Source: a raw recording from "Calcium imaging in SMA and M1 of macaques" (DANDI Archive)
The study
The authors image projection neurons in deep layers of the supplementary motor area (SMA) and primary motor cortex (M1) of four rhesus macaques, at rest or during arm reaching, to compare activity between conditions and test for synchrony and repeating sequences.

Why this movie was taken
It is one of many recordings collected for those comparisons: SMA of awake female macaque F, 5 years old, at rest, with no task or stimulus. AAV-delivered GCaMP6f, mainly in projection neurons, brightens as calcium rises with firing. A head-mounted one-photon miniscope views the tissue through an implanted gradient-index lens. Left: raw fluorescence, mostly out-of-focus glow. Right: same field, local dF/F above each pixel's 25th percentile in this clip, band-passed to remove glow, black 0 to white +2.5% (asinh scale). Fine speckle there is noise; tissue movement can outline vessels or steady spots. The 150 frames cover 0 to 29.8 s, 0.2 s apart, each averaging two raw frames (10 per s), with pixels binned 4x4. The excerpt was placed around one randomly chosen event from the authors' table; its time and place are not given. Motion and bleaching are uncorrected; the spatial scale is not recorded, and the view may be rotated or mirrored.

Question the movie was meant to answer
Which neurons, if any, show calcium changes at rest, when, and how are they related in time?

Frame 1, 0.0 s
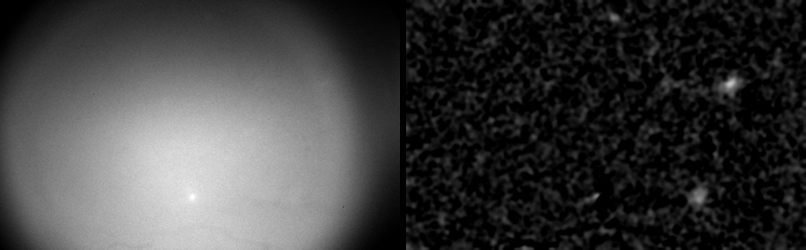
The projection neurons of deep SMA are the output cells of a premotor area, and their axons carry signals toward motor cortex, striatum, brainstem and spinal cord. When such a cell fires, calcium enters through voltage-gated channels and binds GCaMP6f. In other preparations, the sensor brightens within tens to hundreds of milliseconds and fades over roughly a second as calcium is pumped out, longer after a burst, so it reports spiking in smoothed form. With the monkey awake but given no task, the recording probes which cells fire spontaneously, and whether they do so together or in order.

At the start, most of the population shows no calcium above the noise, but two compact, soma-like patches well apart on the same side of the field are already above their own baselines, the upper one more strongly. They are probably two neurons that fired shortly before or as the clip began; one frame cannot say whether their calcium is rising or falling, or whether they started together. A third, fainter spot near the upper edge is uncertain. The brightest raw spot is probably a cell with high resting fluorescence or much sensor; the thin sliver at its position in dF/F could be slight tissue movement rather than firing.

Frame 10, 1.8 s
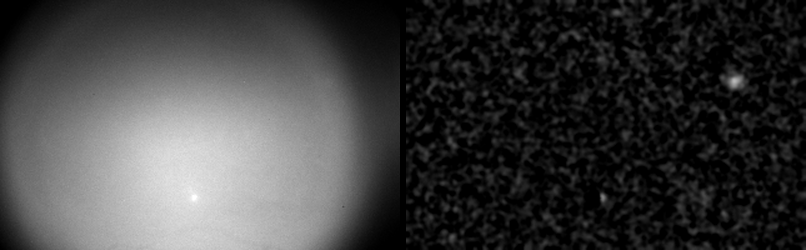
The upper neuron was caught mid-rise at the start: its calcium climbs to a peak at about 0.6 to 0.8 s, when it is faintly visible even in raw fluorescence, then falls, and is still above baseline at 1.8 s. A rise over several hundred milliseconds is longer than GCaMP6f usually needs for a single spike, so the cell probably fired a short burst, and the slower fall reflects calcium being cleared and the sensor releasing it.

The lower neuron does not share this rise. It fades unevenly from the first frame and is near the noise by 1.6 to 1.8 s, so its firing probably peaked at or before the start. The two transients overlap but do not peak together, and one such pair cannot establish a sequence.

A third neuron is active with them. The faint patch at the upper edge brightens into a compact spot at 0.2 s, then weakens over the next second and a half, so it was probably a small burst or a few spikes. Three cells loading calcium within about a second could reflect shared input or chance. The rest of the population stays quiet. The sliver by the bright raw spot changes sides as that spot shifts, supporting tissue movement over firing.

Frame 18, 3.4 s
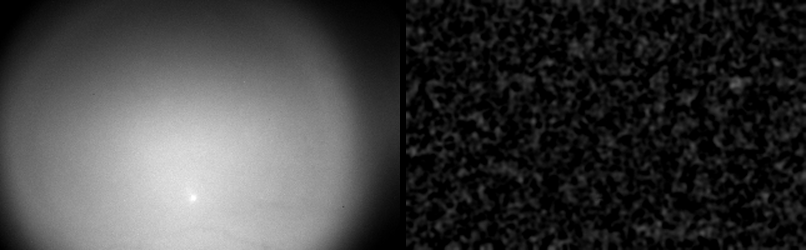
The upper neuron is clearing the calcium left by its burst, with no sign of renewed firing. Its signal is still distinct at 2.0 s, weaker by 2.4 to 2.8 s, and barely above the noise at 3.2 to 3.4 s; the small ups and downs along the way are no larger than the flicker. The fall therefore lasts about 2.5 s from the peak, much longer than the visible rise. Pumping and buffering of calcium, with slow release from GCaMP6f, probably account for this, although sparse spikes during the decline could prolong it, and the asinh scale keeps a dim tail visible.

No other neuron takes over as this one fades, so there is no sign here of activity passing from cell to cell. The sliver beside the bright raw spot flashes at 2.0 s and is gone by 2.4 s; a streak at the upper edge appears in that same frame, which fits a brief tissue shift better than two cells firing together.

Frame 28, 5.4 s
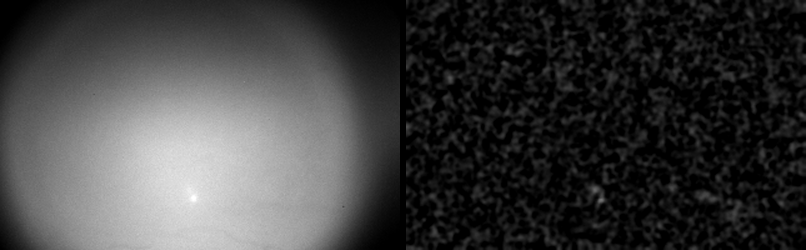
The upper neuron has finished clearing its calcium: its patch is lost in the noise by 3.8 s and does not return through 5.4 s. It therefore shows one isolated transient so far, although single spikes too small to detect could still be occurring.

The most persistent change is now beside the cell-like bright raw spot. A narrow signal appears there weakly at 4.0 s, is clearer from 4.8 s, and at 5.4 s runs from the spot to just beside it, where the raw image also shows a faint extension. The spot itself hardly moves over this interval, while the extension brightens steadily on one side only, so sliding of the tissue within the image plane does not explain all of it. Calcium may be rising in an adjoining process or small neighbouring cell, but a slow change of focus could bring the same structure into view.

Faint patches on the lower right at 5.4 s lie near faint vessel-like lines and are barely above noise, so they do not yet establish that another neuron is firing.

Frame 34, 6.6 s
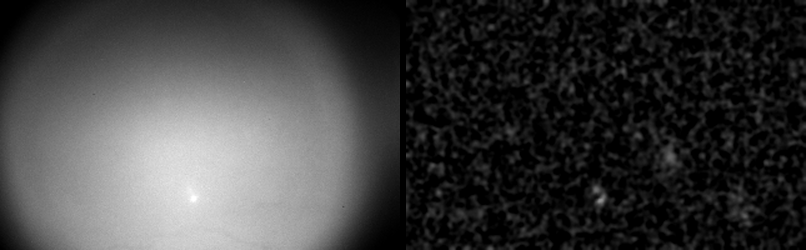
A different neuron, or a small out-of-focus group, has probably been active on the lower right. Its broad patch holds the same place from 5.6 s, is clearest at 6.0 to 6.2 s, and is weak again by 6.6 s. A rise and fall within about a second fits a modest calcium transient, and this persistence makes firing likelier than it looked at 5.4 s. The soft outline suggests a source away from the focal plane, though movement of the nearby vessels is not excluded.

As this signal weakens, two more sites appear between it and the bright raw spot. A compact one brightens at 6.4 s and is nearly gone at 6.6 s, when a separate, broader patch appears nearby. The first is very brief even for GCaMP6f, and the second has only just appeared, so neither an ordered sequence nor a link between cells is established.

The structure adjoining the bright raw spot keeps brightening while the spot stays almost still. A calcium rise in a process or small cell there, or a slow change of focus, now fits better than sideways tissue movement.

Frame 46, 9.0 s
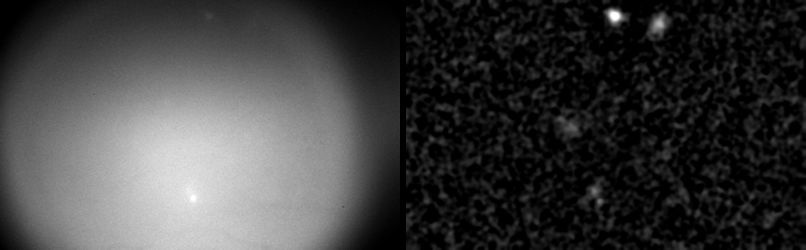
Two neurons near the upper edge now show the clearest activity since the first burst. The right one is active first, holding a small, soft signal from about 6.8 s. The left one switches on by 7.6 s and levels off to 8.0 s. Between 8.2 and 8.4 s both climb steeply together, and both reach their highest signal at about 8.4 to 8.6 s, the left strong enough to show faintly in raw fluorescence. The left stays strong through 9.0 s while the right is already falling. Compact shape and a second or more of signal favour burst firing over tissue movement. The shared step at 8.2 to 8.4 s hints at common input to two cells that otherwise keep separate time courses, though one coincidence could be chance.

The broad patch that appeared at 6.6 s peaks near 7.0 s and is only a trace by about 8.4 s, fitting a modest transient in a probably out-of-focus neuron. Another soft patch appears mid-field at 9.0 s, too new to judge. The signal adjoining the bright raw spot persists and is about at its strongest.

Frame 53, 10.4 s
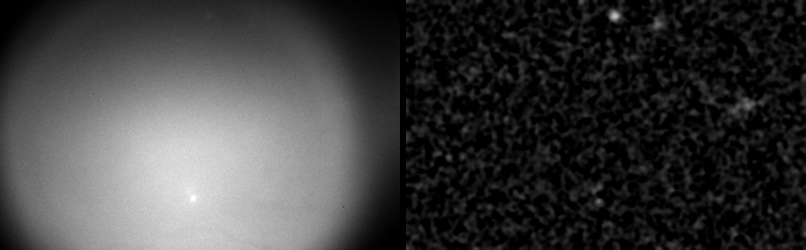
The two neurons near the upper edge are now clearing their calcium, with no sign of a second burst in either. The left one stays strong through about 9.6 s, then dims steadily but is still distinct at 10.4 s. Its neighbour is dimmer throughout and only faint by 10.0 to 10.4 s. The left cell's larger, longer signal suggests that it fired more spikes or kept firing longer, though differences in sensor level or depth could also contribute.

The soft mid-field patch is weaker at 9.2 s and lost by 9.4 s, so it was at most a small transient, possibly from a defocused neuron. A new patch on the right is faint at 10.0 s and holds its place through 10.4 s, spreading slightly. Another neuron may be starting to fire there, but it lies near the dim rim of the lens view, where slight movement could also change brightness.

The structure adjoining the bright raw spot has passed its brightest and is dimming slowly, but has not gone. A rise and fall over many seconds is too slow for one short burst; prolonged weak firing or a slow change of focus could each produce it.

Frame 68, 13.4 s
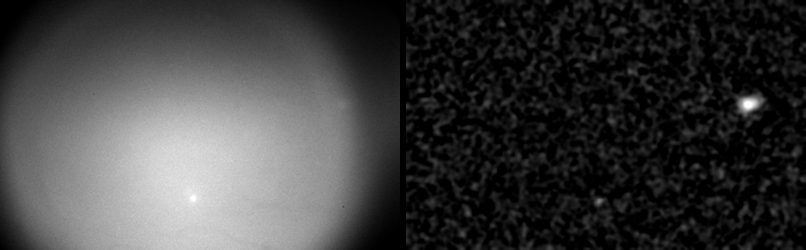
A neuron on the right, near the rim of the lens view, is now firing a strong burst. Its calcium is not detectable at 12.0 s, is distinct by 12.4 s, climbs through 12.8 s and is high enough at 13.4 s to show faintly in raw fluorescence. A compact, soma-like patch that grows in place for about a second favours firing over movement at the rim. A rise this long probably means repeated spikes adding calcium faster than the cell clears it.

The patch seen here at 10.4 s did not lead directly into this burst: it weakens by 10.8 s, lingers faintly to about 11.6 s and is lost by 12.0 s. It is centred on the same point as the burst, so it was probably a small earlier transient in the same cell, about two seconds before.

The left upper-edge neuron finishes clearing its calcium, sinking to the noise by about 12.4 to 12.8 s. Its burst began more than four seconds before this one, so the near handover does not establish a sequence.

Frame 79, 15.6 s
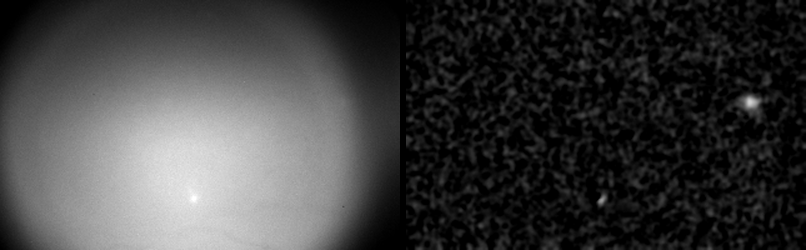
The neuron near the right rim has stopped firing strongly enough to hold its calcium up and is now clearing it. Its signal grows further from 13.4 s and peaks in raw fluorescence at about 14.2 s, then falls steadily to a dimmer but distinct patch at 15.6 s. The climb from about 12.4 s thus lasted about 1.8 s, so the cell probably fired a prolonged train rather than one short burst.

One other neuron is weakly active at its peak. A small patch near the upper edge at 14.2 to 14.4 s sits on the left upper-edge neuron, which had bursts of calcium near the start and again around 8 s, and is nearly lost by 14.8 s. That cell probably fired a few more spikes. Its coincidence with the right-rim peak, nearly two seconds after that train began, is no evidence that one drove the other.

At the bright raw spot, the small adjoining signal persists just below, then becomes a sliver along its side at 15.6 s as the spot shifts that way, which favours tissue movement over firing for that change.

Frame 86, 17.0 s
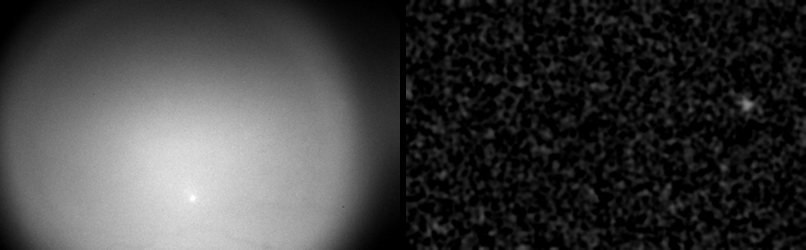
The neuron near the right rim is still clearing the calcium from its long train, with no visible sign of a second burst. Its patch dims gradually from 15.6 s, stays compact and in place, and is weak but still above the noise at 17.0 s. It falls to about a third of its height in roughly 2 s, against about 1.3 s for the first neuron, so it not only starts higher but also declines more slowly. Scattered spikes during the decline would stretch it, as would a large calcium load slowing clearance, or different sensor levels and pumps in the two cells; the smoothed signal cannot separate these.

The rest of the visible population stays quiet: no other patch holds its place above the flicker, so this cell's activity is not followed by a detectable response elsewhere. The sliver beside the bright raw spot is almost gone by 15.8 s and stays lost, too brief a change to support firing there.

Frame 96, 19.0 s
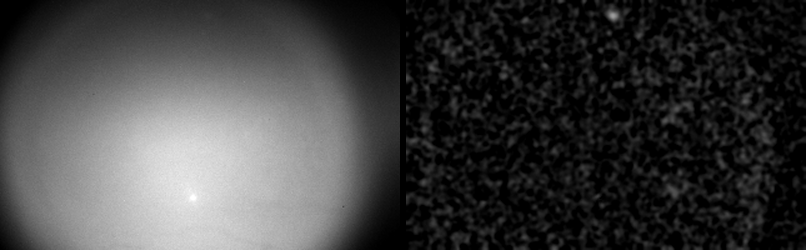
The left neuron near the upper edge has fired again, probably a short, tight burst. Its compact patch is at most hinted at by 18.4 s, strong by 18.6 s, highest at 18.8 s and weaker at 19.0 s, and it occupies the same place as the cell that burst around 8 s and flickered at 14.2 s. A rise completed within a few tenths of a second contrasts with the right-rim neuron's long climb, and suggests that spikes were packed together rather than spread through a train. A soft patch on the right at 17.4 to 18.0 s may be a small transient in a defocused neuron.

The right-rim neuron has nearly finished clearing its calcium, and is at the edge of the noise by 19.0 s. The new burst comes during this dim tail, long after the train itself, so the overlap is no evidence of synchrony.

At 19.0 s faint brightening spreads along the right rim. It is the visible edge of a wider change: the raw glow across the whole tissue view rises by about 1%, while the tissue hardly moves. Summed calcium in many out-of-focus cells and processes could cause this, but so could blood flow or illumination.

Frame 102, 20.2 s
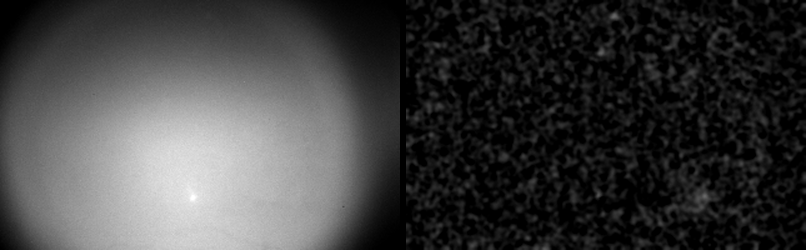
The left upper-edge neuron is clearing calcium after its short burst, with no visible second rise. Its patch stays strong through 19.2 s, dims steadily from 19.4 s and is only a faint point by 20.2 s. This decline is faster than the right-rim neuron's, which fits a smaller calcium load from fewer spikes, though a lower peak also drops below detection sooner.

The rim brightening grows through 19.2 to 19.6 s and is nearly gone by 20.0 to 20.2 s. It follows the raw glow, which rises by 1 to 2% over the whole tissue view within about half a second and then falls, while the tissue shifts very little. In striatum, such shared background glow has been traced to the summed firing of many cells through their dendrites (PMC6338468), so a brief population-wide rise in calcium is possible here; blood flow or a change in light is not excluded. A small patch within it holds its place from 19.4 to 20.0 s, so weak activity in one cell remains possible.

At 20.2 s a soft patch appears on the lower right, close to where the lower neuron was active at the start. That cell may be firing again, but one frame cannot confirm it.

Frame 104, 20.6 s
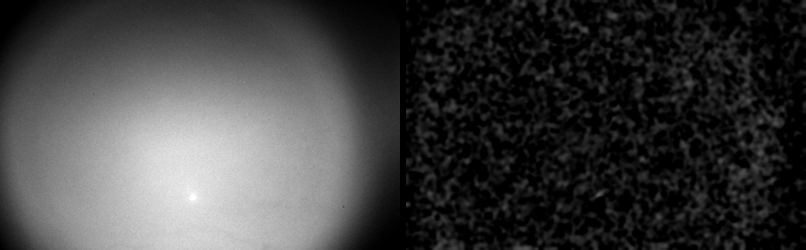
The visible population has fallen nearly quiet again, with no neuron holding a compact signal through 20.6 s. The left upper-edge neuron has cleared most of the calcium from its short burst, sinking close to the noise by 20.4 s. The soft patch on the lower right is weaker by 20.4 s and almost lost by 20.6 s. Because it lies close to where the lower neuron was active at the start, it is probably a few spikes in that same cell, though so small a change could include noise.

The diffuse brightening along the right rim returns from 20.4 s and is broader at 20.6 s, with a weaker counterpart on the opposite side. The raw glow rises again over the whole tissue view at the same time, by about 1%, while the bright raw spot stays within a fraction of its width, so a tissue shift explains little of it. A second brief, widespread rise in out-of-focus calcium would fit, but changes in blood flow or illumination would look the same. The thin sliver beside the bright spot is too slight to indicate firing.

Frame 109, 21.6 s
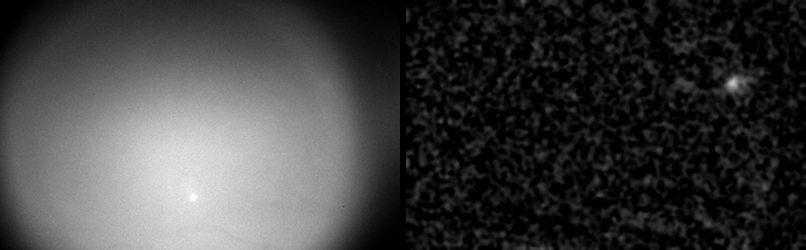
The upper neuron of the clip's opening has begun a second burst. Its site is indistinguishable from noise at 21.2 s, holds a faint, broad patch at 21.4 s, and by 21.6 s has a strong, compact core, centred exactly where the first burst was seen; the right-rim neuron lies clearly apart. Calcium entering the soma probably produces the core, while the softer surround could be scattered light, nearby dendrites or a defocused neighbour. So steep a rise suggests closely spaced spikes, although the peak may not have been reached.

Tissue movement is an unlikely cause, because the tissue holds its position and the rim brightening fades before this rise.

The lower neuron's probable small transient came about 1.2 s before this onset. At the start of the clip, too, the lower cell was already bright while this one was still rising. The same order twice is suggestive, but two cases, one of them cut off by the start, cannot establish a sequence. A small patch on the lower right at 21.2 s is nearly lost by 21.4 s. Faint signal beside the bursting neuron is barely above noise, so co-firing there is unproven.

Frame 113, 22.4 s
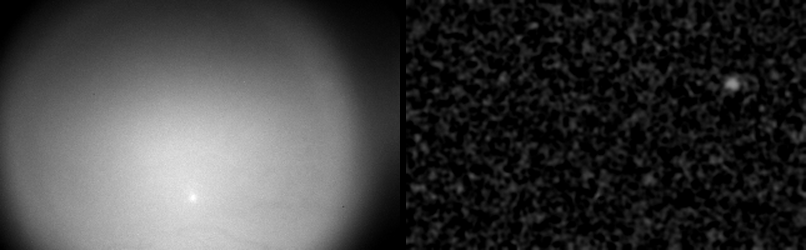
The upper neuron has passed the peak of its second burst and is now clearing calcium. Its patch is brightest at 21.8 s, remains strong at 22.0 s, then weakens by 22.2 s and stays dim but distinct at 22.4 s. Calcium therefore rose for only about 0.4 to 0.6 s, from no detectable signal at 21.2 s, which fits a short, tight burst. It reaches only about 60% of the height of this cell's first burst, so it probably contained fewer spikes.

The signal spreads to one side at 21.6 s, is elongated at 21.8 to 22.0 s, and shrinks to a rounder core by 22.4 s. Calcium in a proximal dendrite could explain this if it cleared sooner than the soma, as smaller processes often do in other preparations. Scattered light falling below the noise as the cell dims is just as likely.

No adjoining cell holds a signal of its own, so the possible co-firing at 21.6 s gains no support. The small lower-right patch of 21.2 s flickers weakly again by 22.4 s, far from this cell, but it is too faint to link to the burst.

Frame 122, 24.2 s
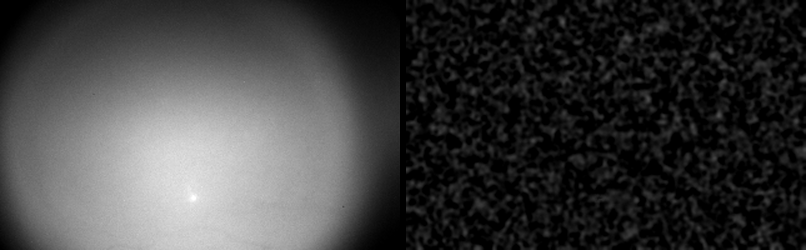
The upper neuron has cleared the calcium from its second burst and shows no third one. Its patch is already weak by 22.8 to 23.0 s, only a thin trace at 23.2 s and lost by 23.6 s. The signal falls to about a third of its peak in roughly 1.1 s, similar to the same cell's first decline and faster than the right-rim neuron's after its long train, so within one cell clearance looks fairly repeatable. As it dims, its outline changes from round to elongated to a narrow sliver, so noise is shaping the faint signal. This weakens the earlier suggestion of a dendrite clearing sooner than the soma.

The rest of the population is nearly quiet at 24.2 s. A soft patch near the upper edge, hinted at 23.0 s, clearer at 23.2 to 23.4 s and nearly lost by 23.6 s, lies at or very close to the right-hand neuron of the pair that burst around 8 s. It could be a few spikes in that cell or in a defocused neighbour, too weak to link to the fading burst. A speck at the bright raw spot at 24.0 s vanishes by 24.2 s, too briefly to indicate firing.

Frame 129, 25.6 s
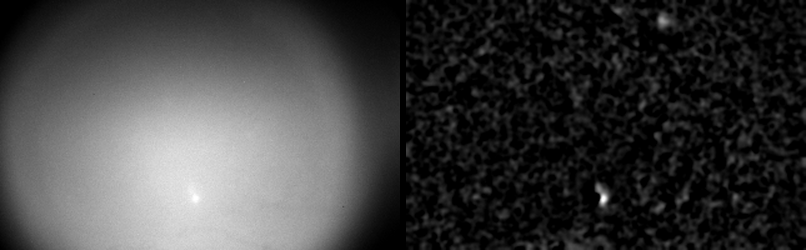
The right-hand neuron of the upper-edge pair has fired another short burst and is now clearing its calcium. Its patch is only hinted at by 24.6 s, strong and compact at 24.8 s, still strong at 25.2 s and weaker by 25.6 s. It lies where that cell burst around 8 s, clearly apart from the left cell that fired at 18.6 s. As before the 8 s burst, a weak, soft signal at the same place came a little over a second earlier, at 23.2 s. The steep rise and slower fall fit closely spaced spikes.

A second, smaller patch farther into the field is absent at 24.8 s, distinct at 25.2 s and lost by 25.6 s, so another neuron probably fired a few spikes while the first cell's calcium was still high. This overlap could reflect shared input or chance.

The strong crescent at the bright raw spot is mostly tissue movement. It grows from 25.2 s along one side as the spot itself shifts that way, with a dark gap on the other side, and faint brightening appears at the lower edge. The raw spot's short extension also reappears, so some calcium rise in an adjoining process remains possible.

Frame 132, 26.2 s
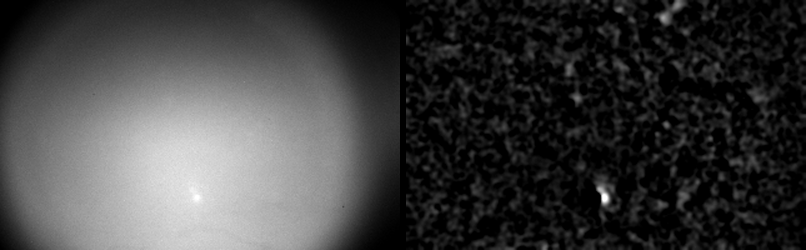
The upper-edge neuron is still clearing calcium from its burst: its patch weakens through 25.8 and 26.0 s. At 26.2 s the signal lengthens toward the edge of the view, with a second bright area beside the fading cell. A neighbour may be starting to fire, or the first cell may have fired again, but one frame cannot separate these from a shift of tissue at the edge.

Tissue movement is now more evident. Dark, curving bands appear on the right at 26.0 to 26.2 s with faint brightening along them, as displaced vessels would produce, so the faint patches there are poor evidence of firing. The strong signal at the bright raw spot persists while the spot continues its slight shift, which still favours movement, though a calcium rise in the cell or its adjoining process could be hidden beneath it.

Two weak mid-field spots are visible from 25.8 s. The one farther from the upper edge holds its place, so sparse firing is possible, but neither grows into a clear transient.

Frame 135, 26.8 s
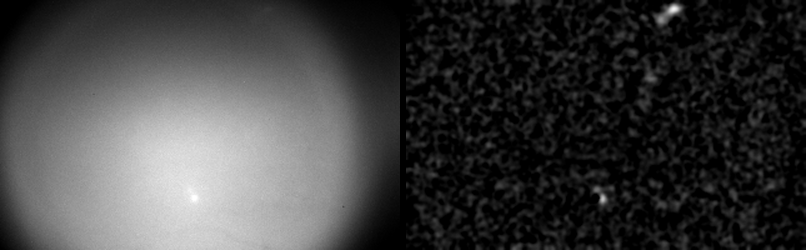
A neighbour of the fading upper-edge neuron is now probably firing. The signal toward the edge of the view strengthens from 26.2 s and by 26.6 to 26.8 s outshines the first cell's site, which dims but stays visible. Two adjoining sites with opposite trends fit one neuron loading calcium while the other clears it. Two parts of a single cell remain possible, and overlap at this resolution cannot show whether one drove the other.

Tissue movement now explains less of this rise: the curving bands on the right fade by 26.6 to 26.8 s as the bright raw spot shifts back and its crescent weakens sharply, yet the edge signal grows. The crescent's close link to that spot's position further favours movement over firing there, although a small calcium rise cannot be excluded.

The mid-field spot that had held its place is lost by 26.6 s, so it never became a clear transient. A soft patch nearer the upper edge at 26.8 s is too new to judge.

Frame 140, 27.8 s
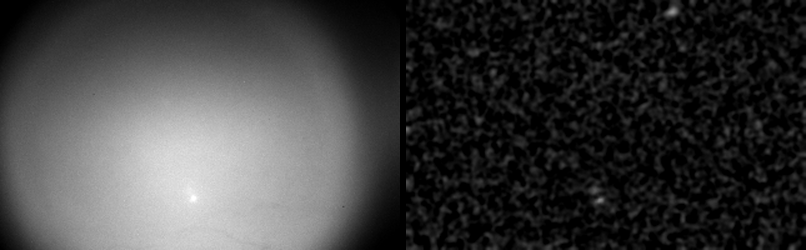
The neighbour at the upper edge has stopped firing strongly and is now clearing its calcium. Its patch stays strong and compact through 27.0 to 27.2 s, weakens from 27.4 s and is dim but distinct at 27.8 s, with no second rise. The first cell's site is nearly lost by 27.0 s, flickers faintly at 27.6 s and is gone at 27.8 s. One site emptying while the other stays bright strengthens the reading of two neurons with separate, overlapping transients, although unequal clearance in two parts of one cell is not excluded. Shared input, a connection or chance could each explain their closeness in time.

The soft patch seen at 26.8 s is lost by 27.0 to 27.2 s, so it gives no evidence of firing. A small mid-field spot is present at 27.4 and 27.6 s and gone by 27.8 s, at the same place as the brief patch of 25.2 s. Its return there makes a real, sparsely firing neuron likelier than noise. At the bright raw spot the tissue has settled back, yet its short extension stays brighter than it was at 24 to 25 s, so the weak signal there is not only displacement; calcium in an adjoining process and a change of focus both remain possible.

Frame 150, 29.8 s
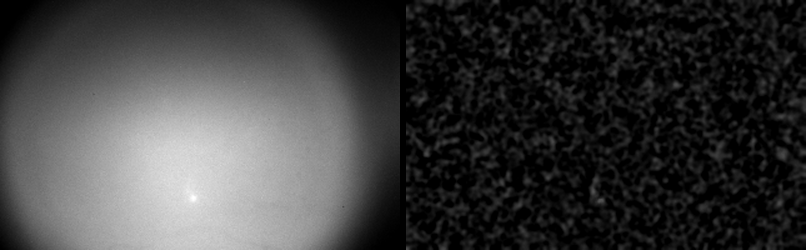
The population ends the clip quiet, as the neighbour at the upper edge finishes clearing its calcium. Its patch weakens through 28.2 and 28.4 s, is a faint point at 28.8 s and is lost in the noise by about 29.2 to 29.4 s, with no second rise. Its decline of about two seconds resembles those after the other short bursts.

A broad, soft patch appears mid-field at 28.8 s and is gone by 29.2 s; it could be a few spikes in a defocused neuron or a passing brightness change, but not a clear transient. The structure adjoining the bright raw spot stays weakly raised to the end, too slow to be called a firing transient.

Over these 30 s at rest, visible firing was sparse but not spread evenly over cells: the upper neuron, both upper-edge neurons, the right-rim neuron and probably the lower one were each active more than once. Transients overlapped at the start, around 8 to 9 s and at 25 to 27 s, and the upper-edge pair rose together at 8.2 to 8.4 s. The lower cell came before the upper one twice. These few coincidences hint at shared input at most, and establish neither population synchrony nor a repeating sequence; the brief field-wide glow near 19 to 21 s leaves a diffuse, population-wide rise open.

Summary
Deep SMA projection neurons carry premotor output. When they fire, calcium enters and brightens GCaMP6f, then is cleared over seconds, so each patch reports smoothed spiking. In this resting monkey, most of the visible population stayed near baseline while a few cells fired, several of them repeatedly. At the start the upper neuron peaked at 0.6 to 0.8 s, with the left upper-edge neuron briefly active at 0.2 s and a lower neuron already fading. The right upper-edge neuron was weakly active from 6.8 s, the left from 7.6 s, and both rose steeply together to peaks at 8.4 to 8.6 s. The right-rim neuron, after a small transient at 10 s, loaded calcium from about 12.4 to 14.2 s, probably through a prolonged train, and needed over four seconds to clear it. Shorter bursts followed: the left upper-edge neuron at 18.6 s, the upper neuron again from 21.4 s, and the right upper-edge neuron again at 24.8 s, with a probable adjoining neuron rising from 26.2 s. Weaker patches may be defocused cells firing a few spikes. Rim brightening near 19 and 20.6 s belonged to a 1 to 2% rise in glow over the whole tissue view, of unknown cause. The crescent at the bright raw spot near 26 s was mostly tissue movement.

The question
The movie answers this partly. It clearly shows which sites were strongly active and when: 0.0 to 1.0 s, 7.6 to 9.6 s, 12.4 to 15.6 s, 18.6 to 19.2 s, 21.4 to 22.0 s and 24.8 to 27.2 s. Quiet frames such as 24.2 and 29.8 s show how sparse firing was. It also shows that the same cells returned. Timing relations are weaker. The upper-edge pair shared a steep step at 8.2 to 8.4 s, and another pair overlapped at 25 to 27 s with offset peaks; shared input or chance could explain both. A lower-then-upper order occurred at the start and again at 20.2 to 21.8 s, but two cases, one cut off by the start, do not establish a sequence. No synchrony of many resolved cells was seen, though a diffuse rise in out-of-focus calcium near 19 to 21 s is possible. Thirty seconds hold too few events to decide. Single spikes, defocused cells and cells masked by movement could be missed.

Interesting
1. A few cells did most of the visible firing. The left upper-edge site was active at 0.2, 8.4, 14.2 and 18.8 s, the upper neuron at 0.6 and 21.8 s, and the right upper-edge neuron at 8.4 and 25.0 s, with a weak signal at or near its site a little over a second before each burst. They could be more excitable or more strongly driven. I am confident that the strong events share sites, less so for the weak ones. Motion-corrected, source-separated traces over the full session would test this, and the lower-then-upper order.

2. Burst form differed: the right-rim neuron climbed for about 1.8 s, others for about 0.4 to 1 s, and it also declined more slowly, to a third in about 2 s rather than 1.1 to 1.8 s. This could mean sustained versus brief input, or different cell types, calcium handling or sensor levels. The difference is clear, its cause a guess. Spike inference, electrophysiology in labelled cells and synchronized video of small body movements could separate these.

3. The bright raw spot itself stayed almost constant in brightness, but a small structure beside it brightened from 4 to about 9 s, faded by 17 s and rose again after 25 s, even when the spot's sideways shifts are allowed for. It could be a process or small cell with slowly changing calcium, or the same structure drifting through focus. My confidence is low. Calcium-insensitive excitation, focus-tracked longer recordings and histology would help.

